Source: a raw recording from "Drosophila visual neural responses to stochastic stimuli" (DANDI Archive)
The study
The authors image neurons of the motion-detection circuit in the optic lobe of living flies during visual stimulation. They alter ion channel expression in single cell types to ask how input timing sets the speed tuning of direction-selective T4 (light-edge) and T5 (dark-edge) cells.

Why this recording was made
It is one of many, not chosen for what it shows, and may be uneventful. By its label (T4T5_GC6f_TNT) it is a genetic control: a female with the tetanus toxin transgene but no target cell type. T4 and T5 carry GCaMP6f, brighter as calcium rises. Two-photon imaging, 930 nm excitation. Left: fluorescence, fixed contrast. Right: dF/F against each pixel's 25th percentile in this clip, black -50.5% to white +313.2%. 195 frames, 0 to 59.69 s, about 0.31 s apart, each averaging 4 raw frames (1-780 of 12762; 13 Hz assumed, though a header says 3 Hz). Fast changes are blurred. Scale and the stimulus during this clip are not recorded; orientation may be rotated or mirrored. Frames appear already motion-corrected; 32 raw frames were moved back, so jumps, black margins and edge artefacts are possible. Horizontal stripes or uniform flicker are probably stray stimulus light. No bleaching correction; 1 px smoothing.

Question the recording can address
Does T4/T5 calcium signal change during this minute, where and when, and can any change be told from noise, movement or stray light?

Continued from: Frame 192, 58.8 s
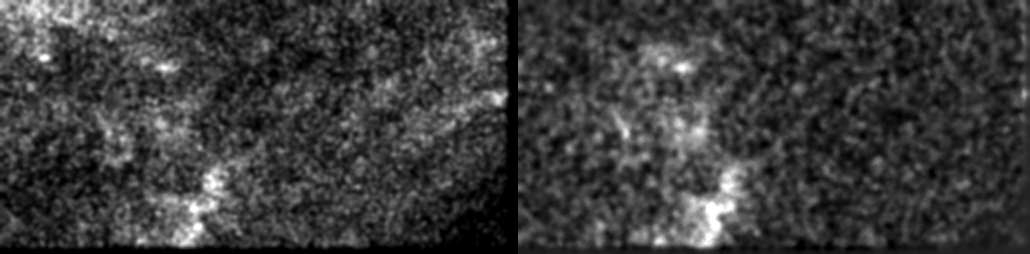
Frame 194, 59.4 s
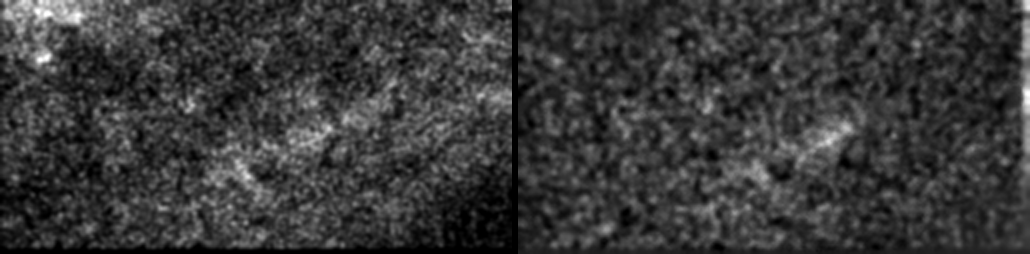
The T4 or T5 calcium signal passes along a chain of neighbouring arbors as the first group shuts down. By 59.1 s the thick arbor at the neuropil border falls to about half while GCaMP6f brightens a branched node further inward to its peak. By 59.4 s the border arbor is at about a fifth, the node at about 40%, and a process still further inward, leading toward the oblique processes, is brightest. Halving in about one 0.31 s step matches the decline after 34.8 s and suits GCaMP6f after a brief drive. The direction is the one taken by the first response at 8.6 to 9.8 s. A stimulus edge crossing retinotopic columns could recruit cells in this order, though the stimulus is unknown.

The tissue moves by less than 1% of the field width between these steps, far less than the signal. The small dark patches beside the last process are no deeper than ordinary dF/F speckle, so they do not indicate displacement. A slanted arbor in a drifting focal plane is still possible, but would have to mimic both the order and the decline at each site. At 59.1 s the unlabelled corner also brightens, as in the earlier responses, so stimulus light is probably rising again.

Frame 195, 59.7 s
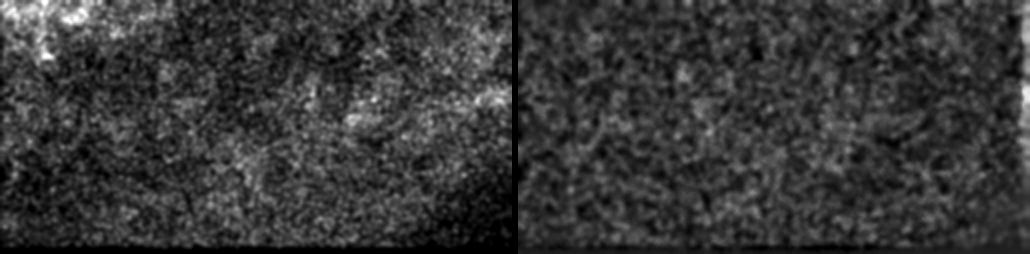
The T4 or T5 response has almost died away at 59.7 s. The process that was brightest at 59.4 s falls to about a third within one 0.31 s step, and the arbor and node behind it are close to their resting level. A last faint patch, near the limit of the noise, lies further on at the start of the oblique processes, where a front moving in this direction would next arrive.

The fall is somewhat faster than at the earlier sites, but still within what GCaMP6f can follow after a brief, small rise. Movement is a poor explanation: the tissue holds its place to within 1% of the field width, and the dark patches beside the process at 59.4 s were ordinary speckle that changes from step to step, as it does again here. The corner patches look fuller and the oblique processes near the border sharper, both neutral in dF/F, so a slight change of focus remains possible.

The background stays raised in neuropil and unlabelled corner alike, as it did after the two earlier responses, so part of it is probably stimulus light. Whether the oblique processes and the border would have followed cannot be told, because the clip ends here.

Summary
T4 and T5 neurons compare differently timed inputs from neighbouring points in the visual field and depolarise to light or dark edges moving in their preferred direction. Calcium entry then brightens GCaMP6f. In this control, groups of arbors responded briefly, in sequence, three times, about 25 s apart.

From 8.6 to 9.8 s a front crossed nearly the whole field, from the tissue edge through a central node (9.2 s) to the oblique processes and far border. At 33.2 s a central band rose, then two fronts moved apart, one along the oblique processes to the border by 34.2 s, the other to the opposite edge by 35.4 s. From 58.2 to 59.7 s a front again started at the first edge and moved inward. Weaker candidates are a spot at 12.6 s, a border group at 36.6 s, spots at 24.6 to 25.2 s and a sequence at 46.2 to 48.0 s.

The whole field, including the unlabelled corner, brightened after 9 and 33 s and faded at about 21 to 25 and 45 to 50 s. The brain moved at 11.1 to 12.3, 41.2, 48.6 to 48.9 and 56.0 s.

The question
Yes, for the strong responses. At fixed sites the signal rose in one or two steps and fell by half about every 0.3 s, while the tissue moved by about 1% of the field width or less and the fronts crossed tens of percent. Their shape and progression exclude noise and stray light. Depth shifts cannot be ruled out at single sites, but would have to mimic ordered travel. Movement episodes displaced the tissue by 3 to 5% and gave paired bright and dark dF/F. The slow background adds the same amount to labelled and unlabelled areas, so it is probably stimulus light. Three other control flies show the same background timing, and two of them clearly respond during the same rises and falls. The responses are therefore probably visual, but direction, speed and tuning cannot be assigned.

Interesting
1. The strong responses came as the light rose, the weak sequences (25 and 46 to 48 s) as it fell. These may be T4 answering light edges and T5 dark ones. Normal T4/T5 hardly respond to full-field flashes (PMC13211874), and the signal travels, so moving edges fit better. Confidence is moderate for edges, low for the cell types. The stimulus log, or imaging T4 and T5 separately, would test this.

2. One front reversed between 9 s and 34 s, and another control fly's front also reversed between its first two responses. Edges moving in opposite directions could do this. The diverging fronts at 33 s might be layers with differently oriented maps, or an outward-moving stimulus. Confidence is low; mapped receptive fields and layer identity would decide.

3. Brain movements at 41.2, 48.9 and 56.0 s came 7 to 8 s apart, perhaps from proboscis or body movements. The movements are certain; rhythm and cause are not. Filming the fly during imaging would test this.

